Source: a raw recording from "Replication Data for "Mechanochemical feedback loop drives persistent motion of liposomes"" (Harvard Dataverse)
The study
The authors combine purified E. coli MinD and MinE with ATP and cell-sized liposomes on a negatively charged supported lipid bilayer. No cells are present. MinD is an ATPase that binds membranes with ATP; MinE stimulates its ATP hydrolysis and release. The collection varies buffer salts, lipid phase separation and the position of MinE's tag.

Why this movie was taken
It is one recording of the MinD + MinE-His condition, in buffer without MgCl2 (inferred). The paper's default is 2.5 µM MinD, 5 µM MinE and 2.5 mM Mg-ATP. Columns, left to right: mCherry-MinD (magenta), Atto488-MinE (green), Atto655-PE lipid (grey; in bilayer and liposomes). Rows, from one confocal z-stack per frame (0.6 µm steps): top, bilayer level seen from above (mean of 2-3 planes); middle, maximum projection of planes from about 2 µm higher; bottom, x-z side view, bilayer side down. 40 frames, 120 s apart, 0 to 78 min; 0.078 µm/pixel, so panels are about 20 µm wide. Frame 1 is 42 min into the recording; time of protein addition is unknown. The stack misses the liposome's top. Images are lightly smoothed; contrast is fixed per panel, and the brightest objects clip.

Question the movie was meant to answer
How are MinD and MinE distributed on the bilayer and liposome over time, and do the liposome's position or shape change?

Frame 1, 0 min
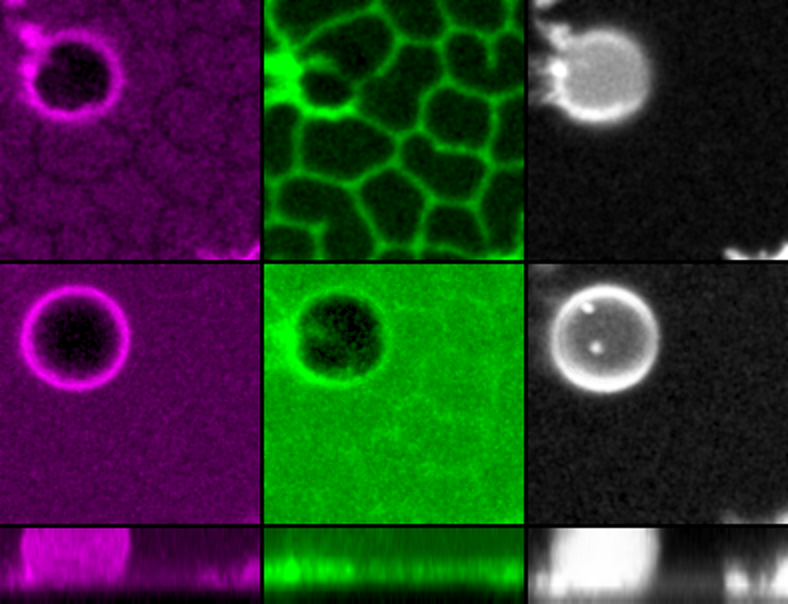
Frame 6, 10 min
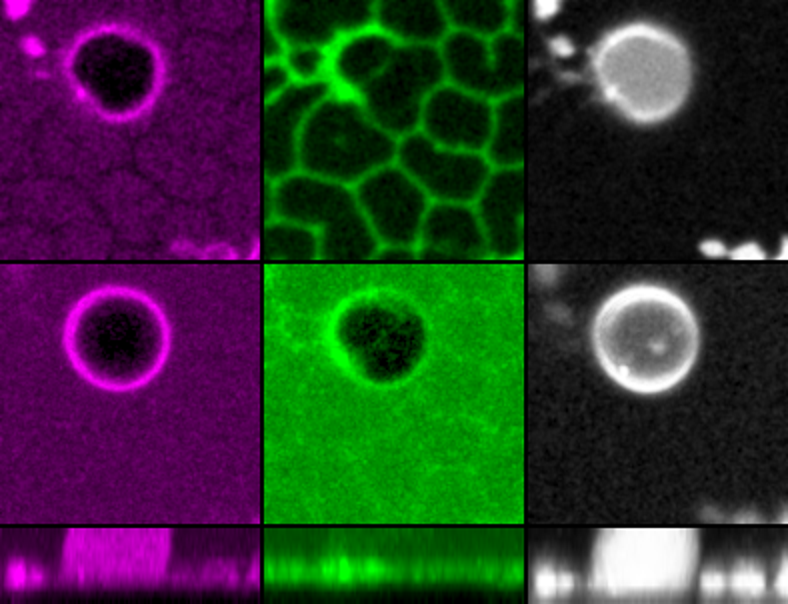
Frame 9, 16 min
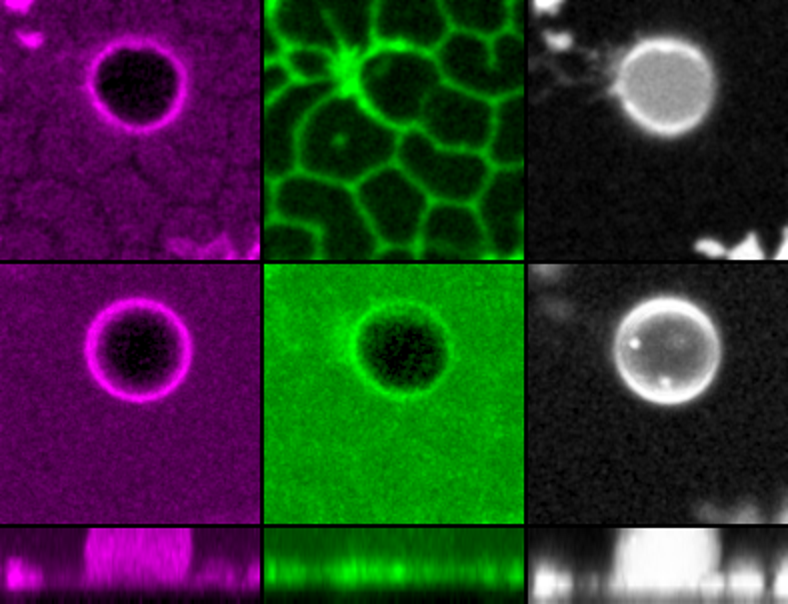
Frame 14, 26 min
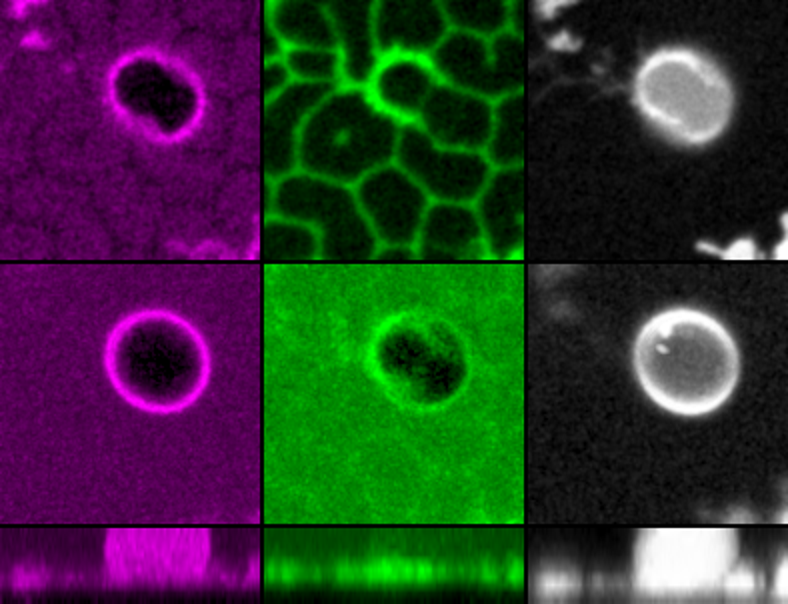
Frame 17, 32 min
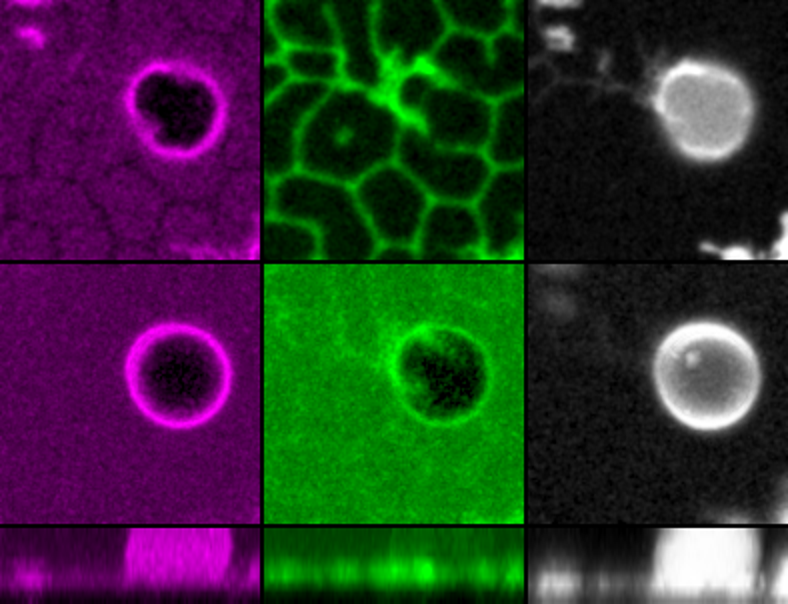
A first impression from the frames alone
A passive liposome migrates about 12 µm with MinE biased to its trailing base. Seen: the liposome moves persistently across the bilayer while the distant MinE mesh stays put, so stage drift is excluded. The strongest MinE at the base (patch, hub, ring, arch, horseshoe) stays on the trailing side through two changes of heading, while MinD rings the mid-level almost evenly. Known: MinE stimulates MinD ATP hydrolysis and release, and MinD binding can alter membrane properties. Inference: a front-rear difference in adhesion or tension, renewed by ATP turnover, propels a vesicle that carries no motor. This may be the study's main result. It ranks high because a nearly stationary pattern accompanies sustained transport.

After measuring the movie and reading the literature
A liposome crawls, MinE gathered at its rear
With two purified bacterial proteins and ATP, a cell-sized lipid bubble crawls about 12 µm across a membrane with one of the proteins, MinE, gathered under its trailing edge; persistent liposome motion is the announced subject of the source study, and what pushes the bubble is not tested by this movie.

What cannot be settled comes first. No movie without ATP or MinE was available, so the cause of motion is untested here, and the one timing test possible does not show MinE leading the way. The pattern itself is real and is the announced subject of the source study.

In 78 minutes one liposome about 9 µm wide travels 12.5 µm along a 15.3 µm path, while the distant MinE mesh moves by no more than 0.05 µm. It runs at about 300 nm/min, slows, speeds up again at 26-32 min, turns by about 70° and nearly stops after 62 min.

MinE at the base lies rearward in 40 of 40 frames, always within 25° of the exact rear. The asymmetry is typically twice that of an outline placed at random on the mesh, though in 11 frames its strength alone is not exceptional. MinD is nearly even. Plane averaging, smoothing and clipping can change the size of the asymmetry but not make it follow the heading.

The arrangement repeats in the four other movies that could be tracked: MinE is rearward in 55 of 55, 85 of 86, 35 of 38 and 26 of 27 moving frames. A fifth agrees by eye. In Combined-15944 it vanishes once the liposome stops, and Combined-13981 is borderline against shifted headings. All are examples deposited by the authors.

The proposed drive is a front-rear difference in adhesion or tension renewed by ATP turnover. The dataset's title, 'Mechanochemical feedback loop drives persistent motion of liposomes', points the same way, but the article could not be opened.

Two measurements argue against reading the rear patch simply as a motor. MinE follows heading by 2-4 minutes with broad rims, 0-2 with a narrow one, and 6-12 just outside the liposome, as a trail would. Other movies mostly agree, but 3364-1 shows no lag or a one-frame lead. And the asymmetry is undiminished when speed has fallen tenfold; a nearby lipid aggregate might explain the stop, but a 1.3 µm gap remains.

The liposome also leaves faint branched lipid strands on the MinE lines it has crossed. At equal MinE brightness, lipid there is about twice that of bilayer never crossed, so it is not bleed-through. The rear MinE may partly be such contacts drawn out by motion. The nearest paper opened, PMC7986748, shows Min proteins pulling tubes and spreading flat vesicles on a bilayer.

Verdict: confirmed and in the source paper. Only the lag and trail might add anything, and they need more liposomes, faster sampling and the unread paper.

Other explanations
1. Rear MinE is a wake: motion leaves lipid tubes and MinE-rich contacts that mark the rear without pushing. For: lag 0-4 min at the rim and 6-12 min just outside; MinE behind or level with heading in 4 of 5 tracked movies; lipid strands only in swept bilayer. Against: a near-zero lag is also what an overdamped drive gives; 3364-1 shows 0 or one frame ahead; a wake does not say what moves the liposome. About 0.45 as the main reason for the correlation; compatible with feedback.
2. Recoil from the left-hand aggregate or elastic tethers. For: necks and tethers on that side early. Against: tethers pull backward; motion lasts over an hour, with turns and a speed-up at 26-32 min. About 0.05.
3. Stage drift or flow. Drift is excluded by the still mesh. Flow is not directly tested; aggregates stay in the field and headings change (inference). About 0.03.
4. Chance overlap with the mesh. For: 11 of 40 frames are no stronger than the 95th percentile of random placements. Against: direction is rearward in 40 of 40. About 0.01.
5. Final stop caused by the corner aggregate: the gap closes but 1.3 µm remains at bilayer level. Cannot tell; tethering or ATP depletion is equally possible.

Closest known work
Nearest paper opened: PMC7986748. MinDE with ATP deforms flat vesicles on a supported bilayer into tubules and makes them spread by adhesion, with an estimated tube force of 0.84 pN. Same: proteins, supported bilayer, adhesion, tubes, mechanical work. Differs: oscillations and flat vesicles; the passages read do not describe a whole liposome travelling with rear MinE. Left as new relative to it: persistent travel with rear MinE, which the source paper's title already claims in substance; beyond that only the lag and the lipid trail, which that unread paper may contain.
Source paper: no PMC id, title read in the record, article not opened; same phenomenon and same movie.
PMC12080341 (opened): giant vesicles drift up an imposed DNA-ligand gradient. Same: adhesion-driven motion without a motor. Differs: imposed gradient, passive.
PMC6823393 (abstract only): Min proteins inside liposomes deform them periodically; no directed travel in the abstract.
PMC6956199 (abstract only): review of self-propelled cell-like compartments.

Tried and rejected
Stage drift by registration of the far mesh: at most 0.05 µm. Chance mesh overlap, 68 random placements: rejected for direction, but strength alone is inconclusive in 11 of 40 frames. Bleed-through as source of the lipid trail: rejected by matched MinE brightness. Speed against asymmetry: Spearman 0.54 within one track, but autocorrelated and contradicted by the strong dipole at the stop, so not claimed. MinE leading motion: in no main-movie setting; one frame ahead in some 3364-1 settings. MinD dipole as cue: 0.05-0.10 and no better aligned than shifted headings. Contact with the corner aggregate: gap remains, undecided. Threshold and rim choice in the other movies: varied, result holds. The first tracking run on other movies crashed; rerun in a check. In-plane liposome area there changes up to threefold, so centroid steps partly reflect shape or height.

